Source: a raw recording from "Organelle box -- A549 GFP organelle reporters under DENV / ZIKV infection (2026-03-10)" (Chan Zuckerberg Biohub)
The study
Live A549 human lung adenocarcinoma cells, each well carrying one GFP-tagged marker (NPM1, H2BC21, ACTB, SLC3A2 or G3BP1), were imaged in 3D every 6 h on a spinning-disk confocal, in two uninfected wells and in wells given Dengue or Zika virus. The collection allows each marker and cell shape to be compared with and without infection.

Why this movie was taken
It is one field of an uninfected control well (A4), one of 31 control fields with this marker; fields of one well may overlap and are not independent replicates. Left: GFP-tagged SLC3A2, a plasma membrane marker, as a maximum projection that may not span the whole cell depth (gamma 0.7, fixed contrast; the brightest parts can saturate). Right: label-free phase reconstructed from brightfield, one plane. Scale 0.353 µm per pixel. There are only 4 frames, at 0, 6, 12 and 18 h after the first; cells can move, divide or detach unseen between them. Filming began a few hours after virus was added to the infected wells; this well is a control. No correction for bleaching, drift or focus was added.

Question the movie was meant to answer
Without virus, do the SLC3A2 signal and the cells' number, shape and arrangement change over 18 h, and if so how?

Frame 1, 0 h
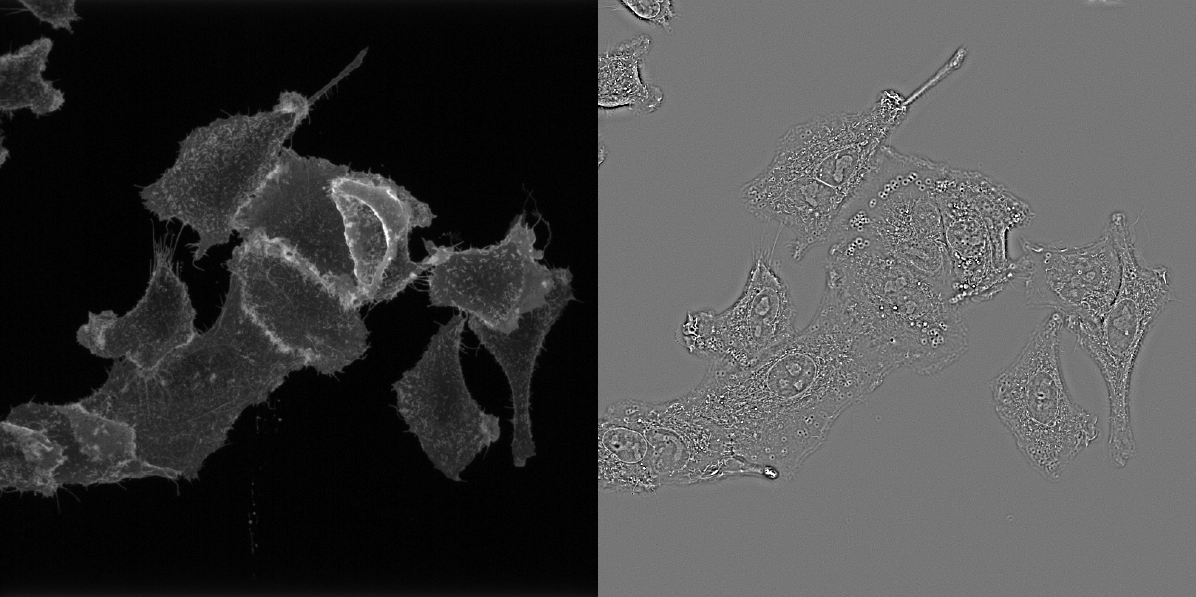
SLC3A2 (CD98hc, 4F2hc) is the single-pass heavy chain that carries amino acid transporters such as LAT1 and xCT to the cell surface and, in other work, also binds β1 integrins. Its GFP tag therefore outlines the plasma membrane of these A549 cells, which normally spread, crawl, form loose epithelial islands and divide about once a day. This uninfected well tests how much membrane signal, cell number and arrangement shift over 18 h without virus, the baseline for judging Dengue or Zika effects.

At the start, about fifteen cells, some cut by the field edge, are well spread over roughly a third of the substrate, with a central island and a few neighbours. SLC3A2 covers whole cell surfaces and picks out short specks and ridges, probably dorsal microvilli, along with fine filopodia or retraction fibres at free edges. It is brightest where cells meet and around one crescent-shaped region in the island, about 2.5 times the nearby flat surface. There, one cell's thin edge probably lies against its neighbour; a maximum projection does not add up separate planes, but membranes closer than one optical section still blur together, so brightness need not mean more protein per area. One cell extends a long, thin process from its ruffled tip, suggesting a migrating or retracting cell. Phase shows intact nuclei with nucleoli and vesicle- or droplet-like granules in the cytoplasm; no cell is clearly rounded for mitosis or dying.

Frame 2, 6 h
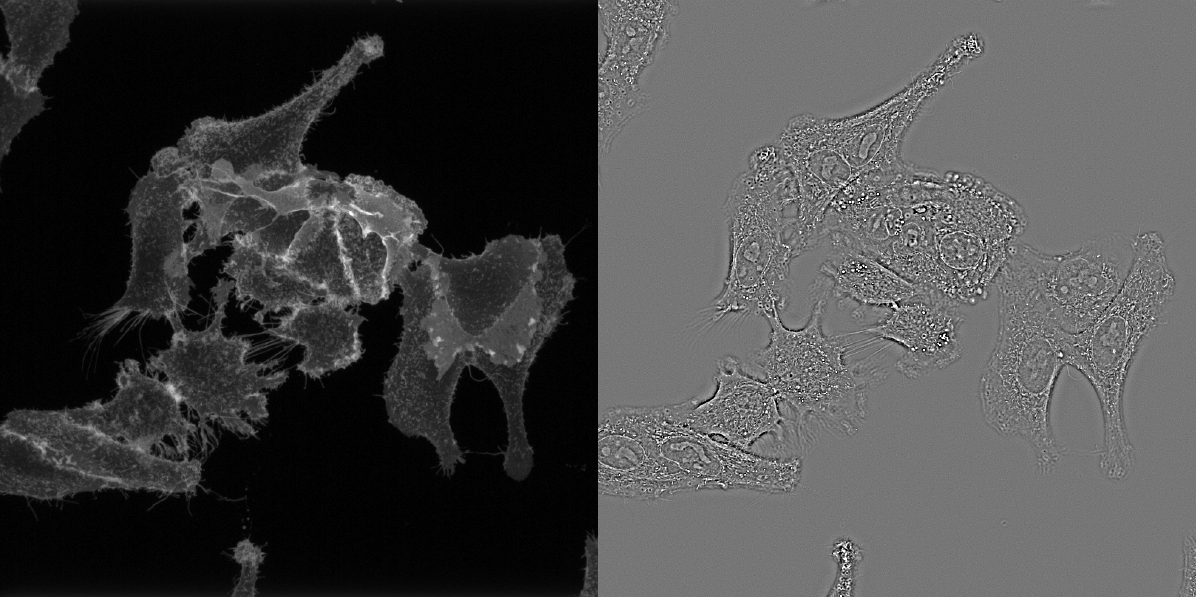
Without virus, the cells have rearranged extensively in 6 h, by crawling and probably by dividing. Each of two broad cells, in the middle and lower part of the island, has been replaced by a pair of small, compact, thick cells within its old footprint. The gaps around them are spanned by parallel retraction fibres. Two pairs from two cells fit daughters respreading after mitosis, which in other epithelial cells follow such fibres back into the mother's footprint (PMC7614879). No mitosis was caught, so contraction with migration from outside remains possible.

The small cell at the island's left has probably crawled about 20 µm to join the upper cell, its retraction fibres pointing back toward where it sat. The upper cell now fills much of its earlier thin process as a broad extension whose tip lies within about 7 µm of its old place, so that process was probably an anchored protrusion rather than a tail being withdrawn. On the right, a third cell has joined the two that already overlapped. SLC3A2 forms smooth sheets there, two to three times brighter than the exposed surfaces, as expected if thin overlapping membranes blur within one optical section. Exposed surfaces keep their speckled ridges at broadly similar brightness. Phase shows intact nuclei in the flat cells but cannot resolve them in the compact ones; no clear cell death is seen, so this remodelling belongs to the uninfected baseline.

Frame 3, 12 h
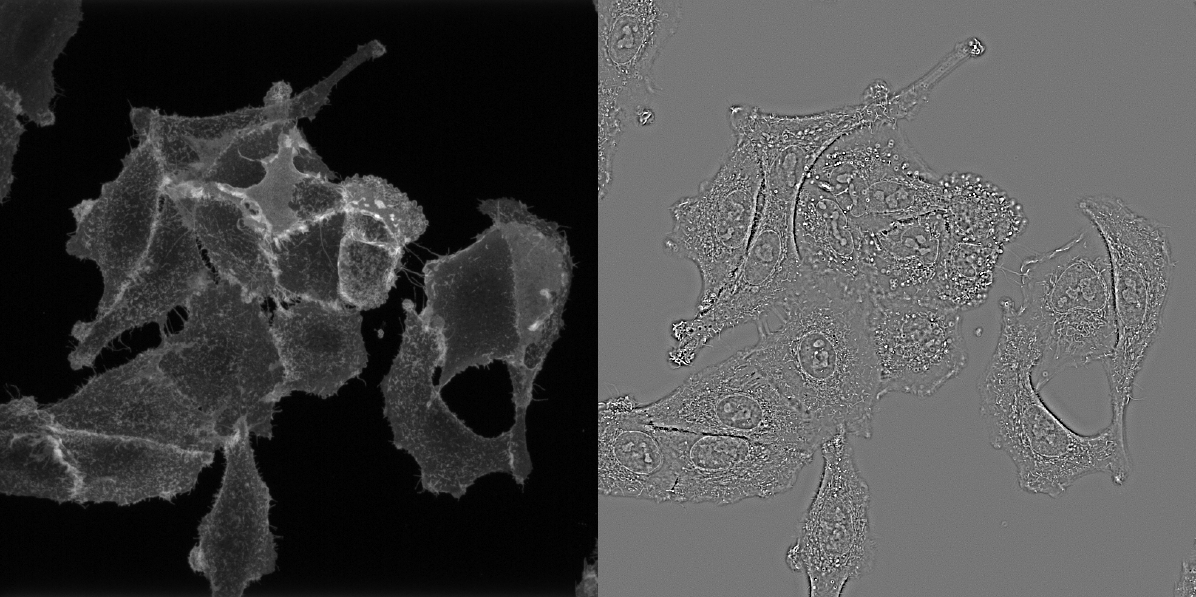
The uninfected cells have spread and knitted together over these 6 h, raising their cover from about 34 to 44% of the field and turning the scattered lower group into a nearly continuous sheet. The compact cells there have flattened, probably by lamellipodial spreading and renewed adhesion, and most of their retraction fibres have given way to cell contacts. The two that replaced the lower broad cell now lie side by side, each with one clear nucleus. This strengthens the case for a recent division, though none was seen. Fine SLC3A2-positive bridges still cross the remaining slits.

A spindle-shaped cell, of which only the tip was visible earlier, has moved in from below and met the sheet, so migration also changes the local count. The upper process has thinned again while its tip stays put, supporting persistent anchorage. In the right-hand trio, the lower cell has reached across to its neighbour's tail, where a fine fibre already ran, closing the open arch into a ring.

At the island's right edge, where phase showed one large nucleus 6 h ago, two compact, granular cells now share a straight SLC3A2-rich border. They are probably new daughters, and no cell shows clear death. SLC3A2 still marks speckled surfaces at similar brightness, with a smooth star-shaped patch in the island two to three times brighter, probably overlapping membrane.

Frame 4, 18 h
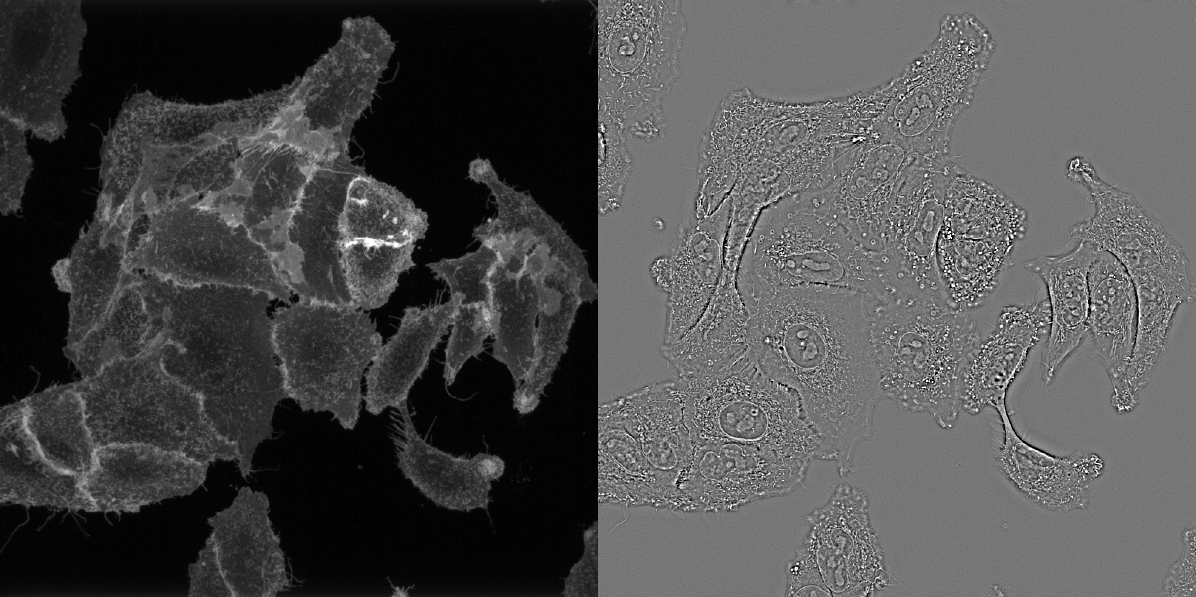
Without virus, the cells keep remodelling in both directions: the main island closes its gaps and spreads further, while the right-hand ring breaks open. In the island, spreading cells have closed the slit on its lower left, and the star-shaped SLC3A2 patch has given way to several smaller smooth patches, as expected if overlapping lamellae slide over one another. The thin upper process is now a broad lobe, reaching about 10 µm farther, with a nucleus toward its base some 38 µm behind the tip. A cell body has probably advanced into this anchored path, though which cell it belongs to is uncertain.

On the right, the broad, sparsely speckled cell has been replaced by two narrow cells side by side, each with a nucleus and the same sparse surface, probably its daughters. The lower cell's place is taken by a dumbbell of two lobes joined by a thin neck with retraction fibres. Each lobe appears to hold a nucleus, so this too may be a division, although two unrelated cells in contact could look alike. The spindle cell below has broadened and lost contact with the sheet across a gap of only a few micrometres.

The two compact, granular cells at the island's edge remain paired, and their shared border has brightened at least 1.5-fold, to saturation, probably as tall apposed membranes. Elsewhere SLC3A2 stays broadly similar, and no clear death is seen. Over 18 h, uninfected cells vary far more in arrangement than in overall signal.

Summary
SLC3A2 is the heavy chain that brings amino acid transporters to the cell surface, so its GFP tag shows how A549 cells arrange their plasma membrane. At 0 h, about fifteen well-spread cells, some cut by the field edge, form a loose island with scattered neighbours. By 6 h two broad island cells have each been replaced by two compact cells amid retraction fibres, as expected after division, while three cells on the right have closed up. By 12 h the compact cells have respread into a nearly continuous sheet, a granular pair has probably formed from one cell at the island's right edge, the right-hand trio has closed into a ring, and a spindle-shaped cell has crawled in from below. By 18 h the island has closed its gaps and spread further, and the right-hand ring has broken into narrow, probably newly divided cells and a necked pair of lobes; the spindle cell has lost contact with the sheet across a narrow gap. Adhesion, protrusion, contraction and division probably drive these changes. Exposed membrane keeps its speckled, probably microvillar texture, while contacts and overlaps brighten locally. No mitotic rounding or clear death was captured here, although rounded cells and cell pairs occur in other uninfected fields.

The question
Largely answered for this field. Number, shape and arrangement change without virus. Visible nuclei or cell bodies rise from about 15 to 17, 20 and 24 (counted by eye, uncertain by two or three), and cells cover about 31, 34, 44 and 50% of the field. Probable divisions (two before 6 h, one before 12 h, one or two before 18 h) explain part of the rise, and entry across the field edge explains some of the rest; 6 h gaps hide the events themselves. The cells compact and then respread by 12 h, and from 12 to 18 h the island closes up while the right-hand ring breaks. The median SLC3A2 signal rises about 10% by 6 h and then stays level; three other uninfected fields, one from this well and two from another, also end about 12 to 13% higher and gain cover. There is thus no net fading, but a small rise could come from expression, cell thickness or focus. Bright patches move with contacts and overlaps. Control fields alone cannot show what infection does.

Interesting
1. A thin process keeps its tip within about 7 µm from 0 to 12 h while its shaft widens and thins; at 18 h it is a broad lobe with a nucleus toward its base, about 38 µm behind the tip. This could be a durable adhesion that guides cell body movement. Moderately sure of the anchorage, less of the guidance. Test: image paxillin and nuclei every few minutes, and perturb integrin β1.

2. Smooth, sharply bounded SLC3A2 patches occur from the first frame: the island's crescent and a small right-hand patch at 0 h, larger right-hand sheets at 6 h, a star at 12 h and several patches at 18 h. Those measured from 0 to 12 h are about two to three times as bright as exposed membrane. Probably lamellae slide under or over neighbours, with few microvilli there. A maximum projection does not add planes, so the extra signal suggests membranes closer than one optical section, or local enrichment. Fairly sure of overlap. Test: z-sections and mosaic two-colour labelling.

3. A compact, granular pair occupies the island's right edge at 12 and 18 h, where phase showed one nucleus at 6 h, ending with an intensely bright, saturated shared border. They are probably daughters that stay compact and tightly joined; similar pairs with bright borders occur in other control fields. Moderate confidence in division, low in why they do not flatten. Test: lineage tracking, lipid and lysosome dyes, and surface SLC3A2 staining normalised to a general membrane dye.

